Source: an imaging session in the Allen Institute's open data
# One familiar picture slowly switches on the VIP cells in a patch of visual cortex

In a mouse that knows a set of pictures well, the VIP interneurons of the visual cortex are expected to fall quiet whenever one of them appears. In the patch of cortex described here, seven of eight familiar pictures did leave them fairly quiet. The eighth did something else. Its first flash had little effect, but as it was repeated the VIP cells grew more active, for seven seconds and more. Every recorded cell preferred this same picture, and one flash of any other shut the activity down.

These cells therefore reported a combination of two things: which picture was present, and how long it had been repeating. The session also caught them on the first day that flashes were ever left out of the sequence, and through ten showings of a film that drove them hard only at first. All of this comes from one field of view in one mouse.

## The circuit and the experiment

VIP cells, named for the vasoactive intestinal peptide they contain, are inhibitory neurons that mainly inhibit other inhibitory neurons. Their chief targets are somatostatin cells, which restrain the excitatory pyramidal cells and also inhibit VIP cells in return. Active VIP cells are thus thought to release a brake on the local cortex. In other work they follow locomotion, respond to weak stimuli and are suppressed by strong contrast (Millman et al., 2020, eLife). In the task used here, they are typically driven by novel pictures and suppressed by familiar ones, and they ramp up during the gaps between flashes (Garrett et al., 2020, eLife).

The cells lay 175 µm deep, in layer 2/3 of the primary visual cortex of a four-month-old female mouse. They expressed the calcium indicator GCaMP6f and were imaged 31 times a second. Of the 30 units called cells below, 14 were bright cell bodies; the rest were dim, and some may be dendrites. Activity is given as the percentage rise of fluorescence above its resting level (ΔF/F), averaged over cells; a steady background signal makes these percentages underestimates. A little screen light reached the detector, which confirmed the stimulus timing to within one frame. Comparisons between pictures use the grey gaps, where that light is the same for all.

For an hour a picture flashed for 250 ms every 750 ms, typically 13 times in a row, before another replaced it. Licking at the change earned water. The mouse had seen these pictures in ten earlier sessions. Five minutes of grey screen came before and after the task, and the film came last.

The mouse ran for 94% of the task, at a median of 30 cm/s. She licked in time for 33% of changes, against 12% of sham changes. She noticed more than that score suggests: on missed changes she slowed on average from 32 to 18 cm/s, and on 41% of them she licked just too late.

## The cells share one favourite picture

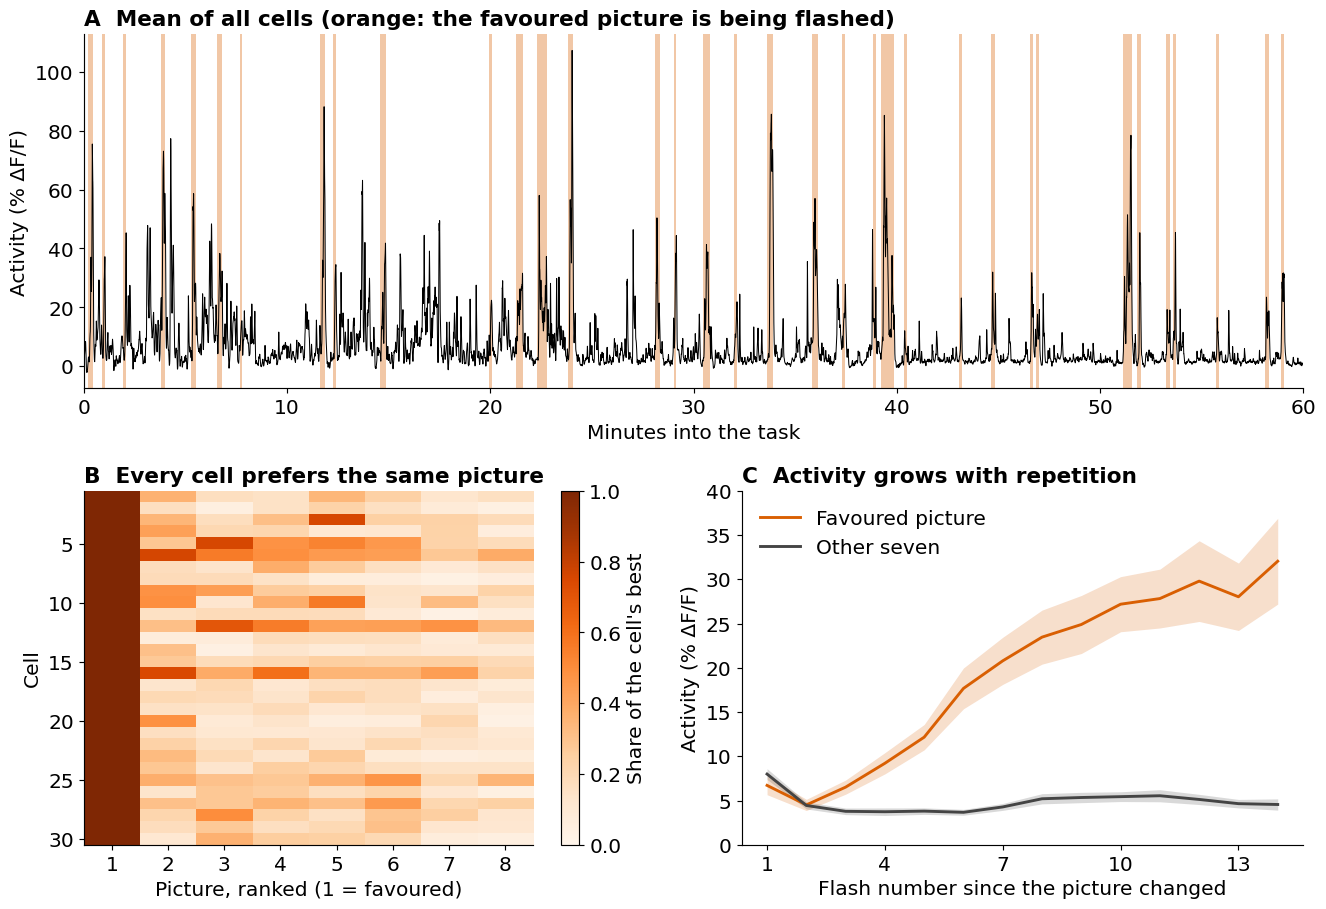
Most of the tall peaks in the hour of activity fall within runs of one picture, catalogued as im062 and called the favoured picture here (panel A; shading around the curves in all figures is the standard error). From the sixth flash of a run onward, it held the cells at 27% ΔF/F. The other seven pictures held them between 3% and 7%. The favoured picture occupied 13% of the task, yet accounted for 55% of the firing inferred from the calcium signals.

All 30 cells ranked it first (panel B), and did so in each of two separate halves of its 35 runs. The cells are not 30 independent witnesses, since they fluctuate together. But none of 5,000 shuffles of picture identity across runs came near the population difference. In 33 of the 35 runs, activity exceeded the level of nine in ten runs of the other pictures.

Behaviour does not explain the preference. Running speed was 33 cm/s during the favoured picture and 32 cm/s during the rest. Pupil size, average gaze, licking and brain motion did not differ either. All 14 bright cell bodies kept the preference when the glow of the surrounding tissue was subtracted in full. Nor was the picture special in the task: the mouse caught 29% of changes to it, close to her average.

The likeliest cause is local. Cells in one small patch look at roughly the same part of the screen, and VIP cells pool input from many neighbours. This picture may place there a pattern, perhaps one of low contrast, that excites VIP cells without strongly recruiting somatostatin cells. That is a guess, because neither the picture's content nor the cells' receptive fields were available. It predicts that a patch looking elsewhere would favour a different picture, or none.

## Repetition builds the response up

The favoured picture did not announce itself on arrival (panel C above). Activity averaged 5% ΔF/F on its second and third flashes and 25% on the eighth to tenth, and it rose in 32 of the 34 runs that could be compared. It was about halfway up by the sixth flash, nearly four seconds in. The smooth curve is an average: in about half the runs, one jump between flashes made up most of the rise. Over the same stretch the other pictures went only from 4% to 6%; just one of them showed a reliable rise, from 3% to 6%.

Calcium piling up in the cells cannot account for this, since inferred firing per flash itself grew about tenfold. Nor is it simply recovery from drinking, since the rise occurred after missed changes (to 23%) as well as rewarded ones (to 30%). The mouse usually braked hard when this picture arrived and regained speed over the same seconds, which may steepen the rise. But four other pictures stopped her as sharply with no such build-up, and in ten runs where she kept over half her speed, activity still climbed from 7% to 16%.

Once built up, the activity was partly locked to the flashes, with inferred firing peaking about 0.26 s after onset, around the moment the picture vanished. Across a flash of the favoured picture, eight cells reliably rose and one fell. Across flashes of the others, about a dozen fell and only a few rose. The favoured picture thus seems to supply a drive of its own, beyond merely failing to suppress.

VIP cells are known to sensitise over seconds during a sustained stimulus, while most somatostatin cells adapt downward (Heintz et al., 2022, Nature Communications). Because the two types inhibit each other, a small advantage could compound: each flash would meet weaker somatostatin inhibition, and the more active VIP cells would weaken it further. This fits the slow rise, although no somatostatin cell was recorded here. What this session adds is that the sensitisation can be almost confined to one natural picture, and can carry across half-second blanks.

## Another picture ends it at once

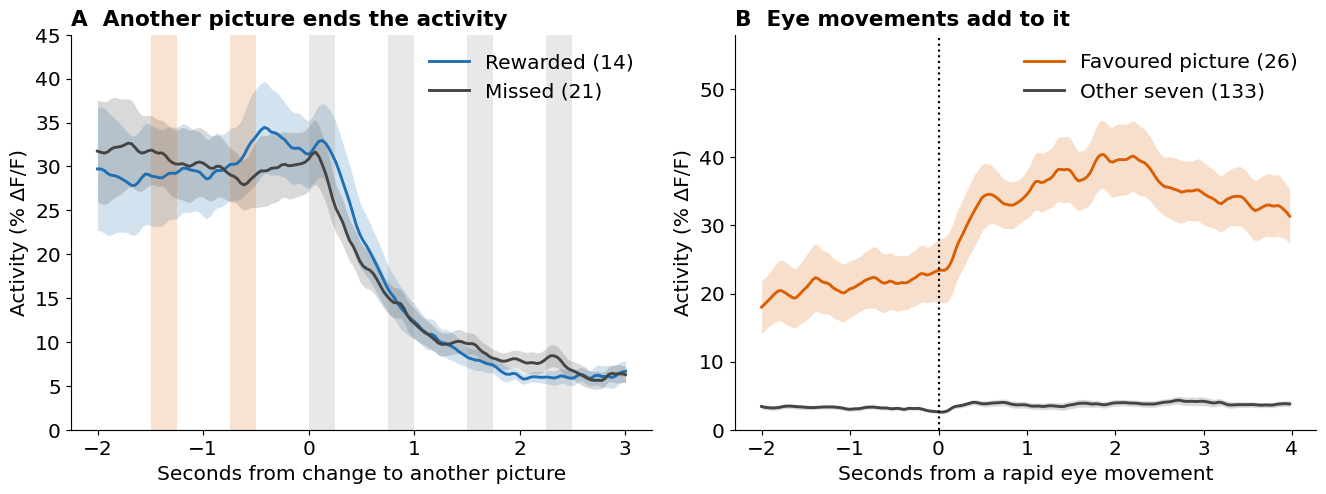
The state that took seconds to build collapsed with the first flash of a different picture (panel A). Inferred firing was down by 84% in the gap following that flash. Fluorescence fell halfway in 0.6 s, and from 31% to 8% ΔF/F in about two seconds. It fell after all 35 such changes. When the favoured picture simply continued, activity stayed up, going from 31% to 33%.

The collapse needed neither reward nor braking. It was nearly the same for rewarded and missed changes, and on ten misses where the mouse kept more than three quarters of her speed, activity still fell from 31% to 9%. Changes among the other seven pictures were different. They lowered activity from 5.8% to 2.3% when the mouse stopped to drink, but hardly at all when she ran on (5.6% to 4.9%).

A simple explanation is that the new picture both withdraws the drive and recruits fresh, unadapted inhibition. Whatever the cause, the VIP state had no visible effect on performance. The mouse caught 38% of changes away from the favoured picture and 32% of the rest, and VIP activity just before a change did not distinguish rewarded from missed ones.

## Eye movements add most when the cells are already active

Several of the largest surges began just after a saccade, a rapid shift of the eye (panel B above). During the favoured picture, saccades were followed within two seconds by a rise of 14 percentage points. Matched moments without a saccade gave 4 points, which is the ongoing build-up. The evidence is modest: 26 saccades in 13 runs, mostly late in the hour, with an excess in 11 of those runs. Saccades were not needed for the build-up, which appeared in 18 of 19 runs where the eye made none.

The push was not confined to that picture. During the other seven, saccades were followed by a brief but reliable rise of about 1 point, from a level of 3% ΔF/F. On the grey screen after the task, 31 saccades were followed by about 5 points, from a level of 16%. Inferred firing doubled after saccades during the favoured picture and tripled, from almost nothing, during the rest.

Saccades bring visual cortex both a shifted image and a non-visual signal from the pulvinar nucleus of the thalamus (Miura and Scanziani, 2022, Nature). Either could provide the push, as could a brief jolt of arousal, and the rise on a blank screen hints at a non-visual part. The same input may arrive with every saccade, and yield more firing when the cells are already near threshold.

## Omission ramps appear on the first day and vary widely

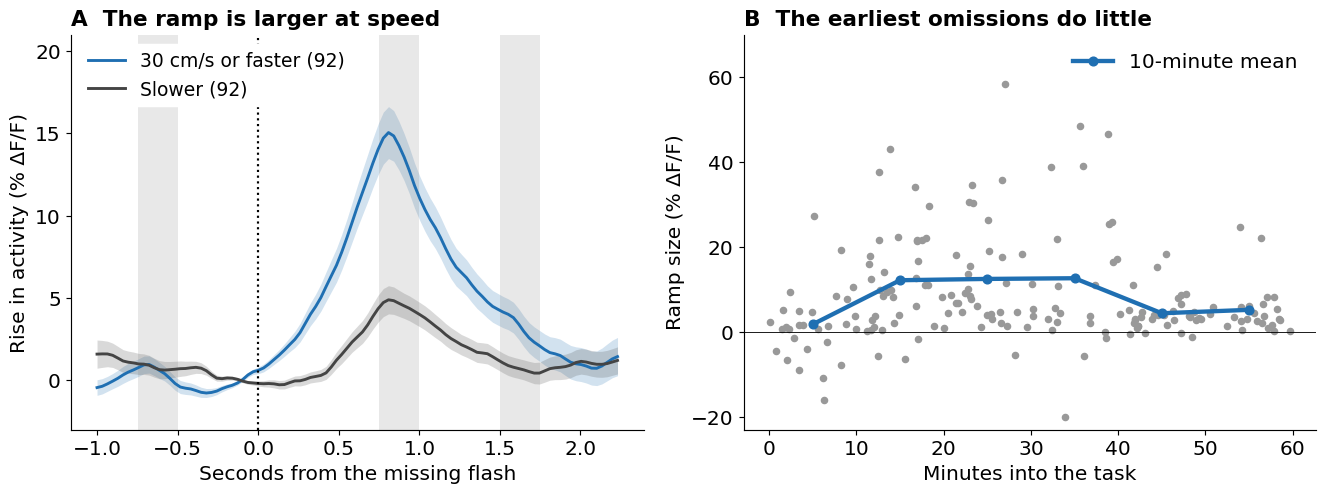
On 184 occasions a flash was left out, something this mouse had never experienced in training. Activity climbed through the lengthened gap, peaked 0.81 s after the flash had been due, and turned down as soon as the next picture arrived. The mean rise was 8 points. It was detectable in 29 of 30 cells, although four cells supplied half of it. Unlike the slow build-up, it did not measurably depend on which picture was repeating.

The ramp is a standard finding, but here it was far from automatic. Only 38% of omissions produced a rise clearly beyond ordinary fluctuation. The ramp averaged 13 points when the mouse was running at 30 cm/s or more and 4 points when she was slower (panel A). But slow running nearly always meant either a pause to lick or the last third of the hour. Away from licking, and at a given stage of the session, the ramp did not grow reliably with speed.

It also changed over the hour (panel B). It averaged 2 points in the first ten minutes, 12 over the next thirty, and 5 in the last twenty, when the mouse had slowed. The weak start was partly behavioural. Among omissions during brisk running, without licking and outside the favoured picture, the ramp was 6 points in the first ten minutes and 17 in the next thirty. One cell ramped almost fully from the first ten minutes, while another tripled its response. Rapid learning is possible, but so is a change of state or of focus.

A pure surprise signal should have been largest for the first omissions, and this one was not. Release from suppression fits better: each picture holds the cells down, and in a long gap they climb towards a level set by other inputs. In agreement, activity went from 3% ΔF/F in the last minute of flashes to 27% in the first minute of plain grey, before fading to about 10%. Electrical recordings in this task likewise find that visual cortical firing ramps through omissions without a break at the expected time (Nitzan and Buzsáki, 2025, Science Advances). The mouse, too, reacted to the returning picture. She licked at 32% of the flashes that followed an omission, against 9% of ordinary repeats and 4% of the omissions themselves.

Running speed was not a general driver of these cells. Speed, pupil and licking together predicted only 2% of the flash-to-flash variance in activity on held-out runs, whereas the stimulus sequence predicted 37%. Nearly all of that came from the favoured picture; outside its runs, the stimulus predicted 3% and behaviour 5%. Even fast running before a blank screen was not enough: after an active first minute, the cells sat at 4% ΔF/F on the opening grey while the mouse ran at 57 cm/s. Because she almost never rested, the familiar contrast between rest and running could hardly be tested.

## A film drives the cells hard, then hardly at all

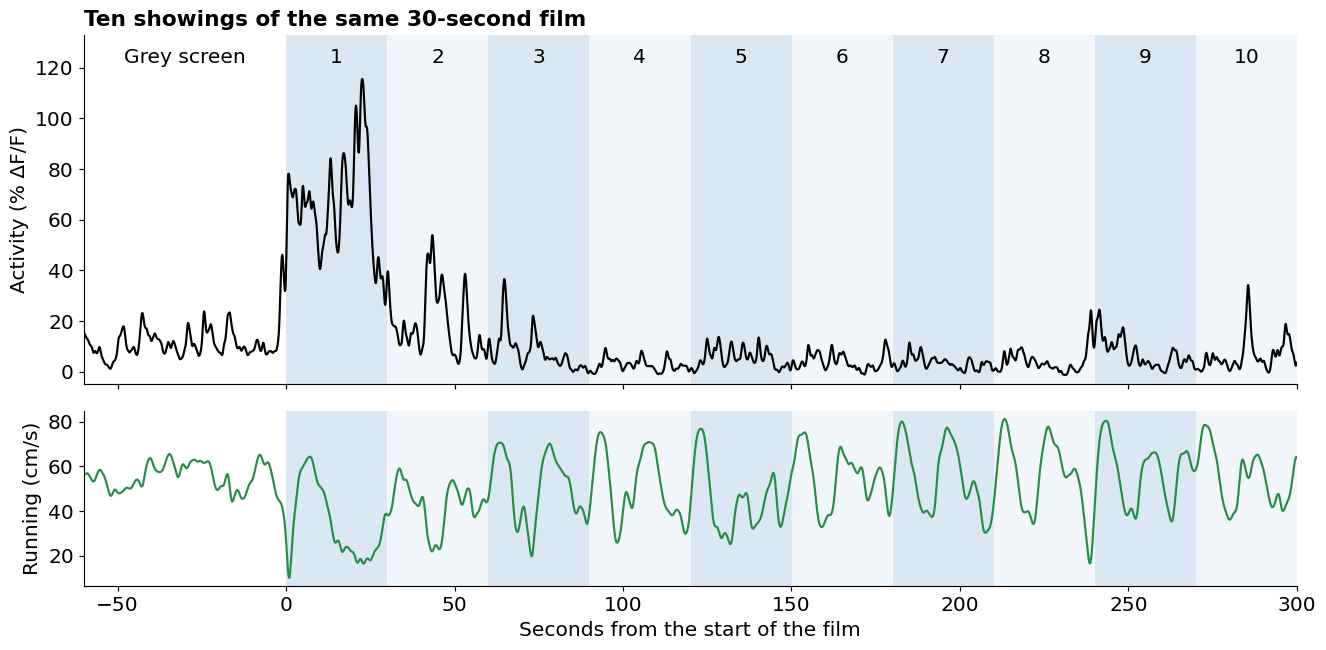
The first showing of the 30-second film raised activity to an average of 66% ΔF/F, twice the level of the most active half-minute of the task. The second showing gave 19%, the third 8%, and the remaining seven averaged 5%. Every cell was most active on the first. The cells were not exhausted, because they rebounded to 38% when the film ended.

Repetition may therefore have opposite effects on the same cells: over seconds the response to one familiar picture grew, and over a minute or two the response to the film all but vanished. The decline resembles the known preference of VIP cells for novelty, although whether this mouse had seen the film before is unknown. Somatostatin cells in layer 4 become more active as a stimulus grows familiar over days (Hayden et al., 2021, Journal of Neuroscience), and a faster version of that shift could be at work.

Startle is a serious rival. The film's onset happened only once, the mouse braked sharply at it, and she ran more slowly during the first showing (34 cm/s, against 53 for the last seven), though the cells stayed active when she briefly regained full speed. Activity also began to rise about two seconds before the film's recorded start, for reasons unknown.

A slower decline ran through the task. From its first quarter to its last, activity during the seven ordinary pictures fell from 9% to 2% ΔF/F, and the fall survived matching for running speed. The tissue drifted, dimming some cells and brightening others, so its size is uncertain, but it appeared in all 30 cells. The response to the favoured picture showed no such general decline. It halved in the 14 cells that dimmed and held at about 25% in the 16 that brightened, which points to drift. The preference thus became relatively sharper over the hour.

## The cells act largely as one group

With the average effects of stimulus and behaviour removed, all 91 pairs of bright cell bodies still fluctuated together. Their median correlation was 0.31, against about zero when the records were shifted in time, and 0.28 after full subtraction of the surrounding glow. One common pattern held 37% of the remaining variance and the next only 9%. Neighbours were only slightly more alike than distant cells, and no clear division into separate teams emerged. Shared excitation, or a shared source of inhibition, would produce this.

The common message can be read from very few cells. From a single gap after the sixth or a later flash, in held-out runs, one randomly chosen cell told the favoured picture from the rest with 75% accuracy, where chance is 50%. Five cells gave 87% and all 30 gave 94%.

Finer detail was present but thinly spread. Telling the other seven pictures apart, where chance is 14%, succeeded 17% of the time with one cell and 43% with all 30. Single omissions were recognised with 58% accuracy from one cell and 75% from all. The whole population predicted only about 10% of the variance in running speed.

## What this suggests

VIP cells are often described as relaying a global state, such as running or arousal, to the local cortex. In this patch, in a mouse that was nearly always running, one picture and its recent history mattered far more than changes in speed or pupil size. Eye movements gave the cells a push whichever kind of picture was showing, but a large one only when they were already active.

If these cells disinhibit their neighbours as they do elsewhere, then a familiar scene can gradually loosen inhibition in particular patches of the visual map, and the next scene can restore it within a second. Whether the pyramidal cells feel this, and whether other patches have favourites of their own, this recording cannot say.

